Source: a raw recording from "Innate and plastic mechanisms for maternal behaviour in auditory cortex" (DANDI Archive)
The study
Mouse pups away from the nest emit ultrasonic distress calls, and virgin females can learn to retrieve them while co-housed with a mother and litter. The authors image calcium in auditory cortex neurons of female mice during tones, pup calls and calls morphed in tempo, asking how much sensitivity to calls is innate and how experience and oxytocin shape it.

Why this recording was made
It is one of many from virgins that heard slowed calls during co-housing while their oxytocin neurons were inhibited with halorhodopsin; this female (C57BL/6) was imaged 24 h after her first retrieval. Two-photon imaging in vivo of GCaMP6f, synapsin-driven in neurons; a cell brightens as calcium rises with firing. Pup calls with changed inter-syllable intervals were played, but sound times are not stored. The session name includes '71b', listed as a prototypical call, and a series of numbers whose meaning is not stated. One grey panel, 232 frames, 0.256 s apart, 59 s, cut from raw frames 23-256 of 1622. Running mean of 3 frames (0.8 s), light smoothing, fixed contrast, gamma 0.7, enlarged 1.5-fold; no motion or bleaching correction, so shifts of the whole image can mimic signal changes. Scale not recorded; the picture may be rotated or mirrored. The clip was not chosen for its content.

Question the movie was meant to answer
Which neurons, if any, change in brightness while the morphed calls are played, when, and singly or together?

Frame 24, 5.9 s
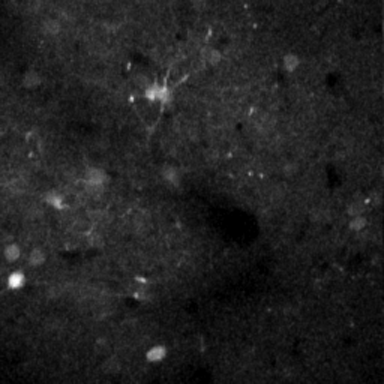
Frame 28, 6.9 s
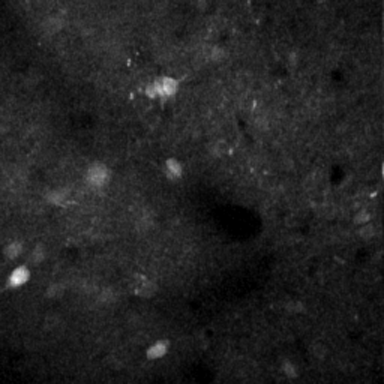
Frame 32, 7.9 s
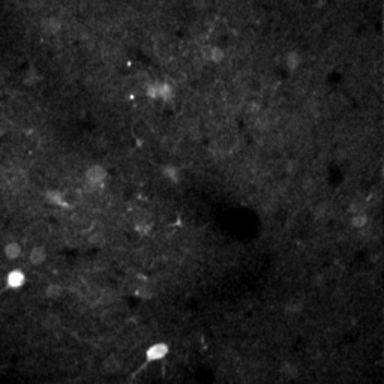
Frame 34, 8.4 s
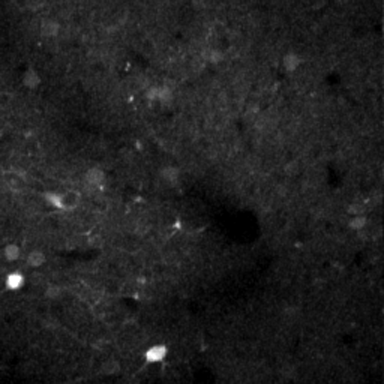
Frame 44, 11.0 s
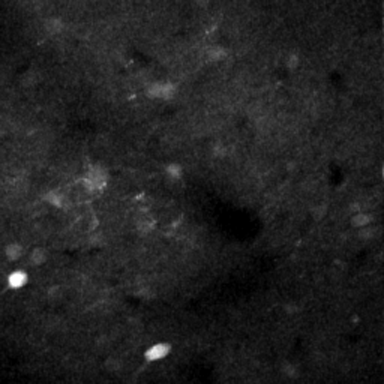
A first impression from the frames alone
Early landmarks return near 55.6 s without the bright touching pair, so the pair's early brightness may include activity. Seen: two blobs beside a small dark gap at 5.9 s reappear in nearly the same arrangement at 55.6 s after being mostly absent, and curved neurites at a similar edge position recur at 55.6-56.1 s. At 5.9 s the touching pair is bright with dendrites; at 55.6 s it is not. Inference: if the plane is back at a similar depth, refocusing alone does not explain the pair's brightness. The same match cautions that the lower paired neuron's 54-55.6 s rise may be partly refocusing. The match is imperfect, since the elongated gap is split at 5.9 s and continuous at 55.6 s, and the vessel-side soma differs, so tilt may matter.

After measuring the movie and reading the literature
One neuron's glow is not only tissue motion
Of two touching brain cells that shine early in the recording, one fades while its partner and surroundings stay steady, so it probably was active, whereas the other's brightness cannot be told apart from tissue movement, and the early-versus-late picture match first offered as proof is not a true depth match.

Two touching cells in auditory cortex are bright early. Do they fire, or did tissue movement bring them into the imaging plane? The reader argued that blobs and neurites return at 55.6 s in their 5.9 s arrangement, so the plane is the same, yet the pair is dark.

That proof does not hold. The blobs do return within about 1.5 px, but they also light up together in five earlier spells, at shifts from about 1 to over 7 px, so they do not mark depth. Frame 24 is displaced 3.7 px and frame 218 0.2 px. Around the pair, frame 24 lies slightly outside the late range of dark landmarks (0.77; late 5th percentile 0.804). This mildly meets the reader's own refutation test.

Other frames support the conclusion for one of the two cells. The frame-24 brightness is almost all the left, star-shaped cell (6.72 against 1.43 late; right 2.03 against 1.41). This cell fades in 3 of 3 measured near-plane episodes, across 2 of 2 recordings of the field: main frames 68-82 (6.35 to 2.32), tones 3-12 (5.57 to 2.61) and tones 175-192 (3.87 to 1.87). The touching right cell changes by at most 0.13 between the ends of each episode. At frame 70 the left cell is 4.32; 23 late frames in 8 separate runs, matched for shift and surround, reach at most 1.56. Frame 13, near frame 24 in shift and surround match, is dark (1.53). Calcium decay after firing is the inference.

Several results limit this. No rise was caught in plane (0 of 3). Left-cell brightness follows displacement (rho 0.53 main, 0.19 tones). The surround measure is weak below 1.5 px, and some matched controls come from one run. There is no z-stack. The right cell peaks only at large displacements (frames 46-48, 7-11 px), and brightened in plane in none of the windows measured; activity and refocusing cannot be separated for it. The lower left soma's late rise occurs with little image shift, but its local depth was not tested.

The 3-frame mean could blur onsets but not create fades of 2.3 s or more; the excerpt hides what came before the first tones fade.

The paper could not be opened; the record says only that videos are unaligned. Vessels as landmarks against axial-motion artefacts are published (PMC7318612). This is one cell in one mouse: a caution about one recording, not new biology. Sound times are missing, so nothing follows about calls.

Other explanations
(1) Refocusing alone. For: correlations above; all 36 frames displaced over 3 px lie in frames 2-57; no rise caught in plane. Against: the left cell fades while its touching partner and nearby soma stay flat. About 0.12 for the left cell. For the right cell it is a serious candidate, about 0.5: 4.7-6.1 only at frames 46-48 with shift 7-11 px and match 0.56-0.60, and never above 1.74 after frame 100. Its similar image in tones frames 37-38 (r=0.95, displaced 6 px) is again at a large displacement (match 0.54).
(2) The reader's route, blobs certify the plane. Rejected at about 0.1: blobs are bright at shifts from 0.1 to over 7 px. They may be active neurites (lower blob v left-edge soma rho 0.59 main, only 0.22 tones).
(3) The reader's caution that the lower left soma's late rise is partly refocusing. It goes 0.18 to 0.45 in frames 212-218, with shift at most 0.7 px in frames 216-219; no local landmark test was made there, so undecided, about 0.25.
(4) Processing. The 3-frame mean mixes neighbouring frames and can blur an onset or smear a moving cell, but over 0.8 s it cannot make fades lasting 2.3-4.4 s. Fixed contrast and gamma were reversed before measuring; clipping would only lower peaks. Excerpting chose the window, and hides what preceded tones frame 1. Single plane, no projection. Bleaching would not spare the touching cell. Below 0.05.

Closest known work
PMC7318612 (opened, passages only), Ryan et al. 2020: axial shifts of several microns in awake mice change the brightness of synaptic GCaMP6f; depth is estimated from dye-filled vessels and a reference volume. Same: vessels as activity-independent landmarks to separate motion from calcium. Differs: second colour and z-stack there, only unstained shadows here, and somata rather than synapses. Left as new: nothing general, only the assignment for one cell in this recording. PMC12121936, PMC6305597, PMC5559509 (not opened): motion-artefact methods. PMC8387235 (opened by keyword, no matching imaging passage): oxytocin and pup care, no bearing.

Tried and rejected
Whole-field dark-landmark correlation: shows no special 24-218 match. Unmasked tiles: pair tile 0.53 v 0.78 at short lag, but the bright pair's filter halo contaminates it. Single-frame masked correlations: too noisy; 24 matches 218 (0.69) no worse than its own neighbours (0.60-0.67), 13 (0.70) or 67 (0.68). Masked match to an 80-frame late average was adopted; it does find the visible displacements, falling to 0.56-0.60 at frames 28 and 46-48 and from 0.86 below 1 px to 0.80 at 1.5-3 px and 0.64 above 5 px, but is weak below 1.5 px (0.85-0.86). Whole-pair brightness was replaced by separate cells. Main frames 34-42 (left 2.98 to 2.33) were not counted as a fade because shift also fell from 3.6 to about 1.2-1.7 px. One script crashed.

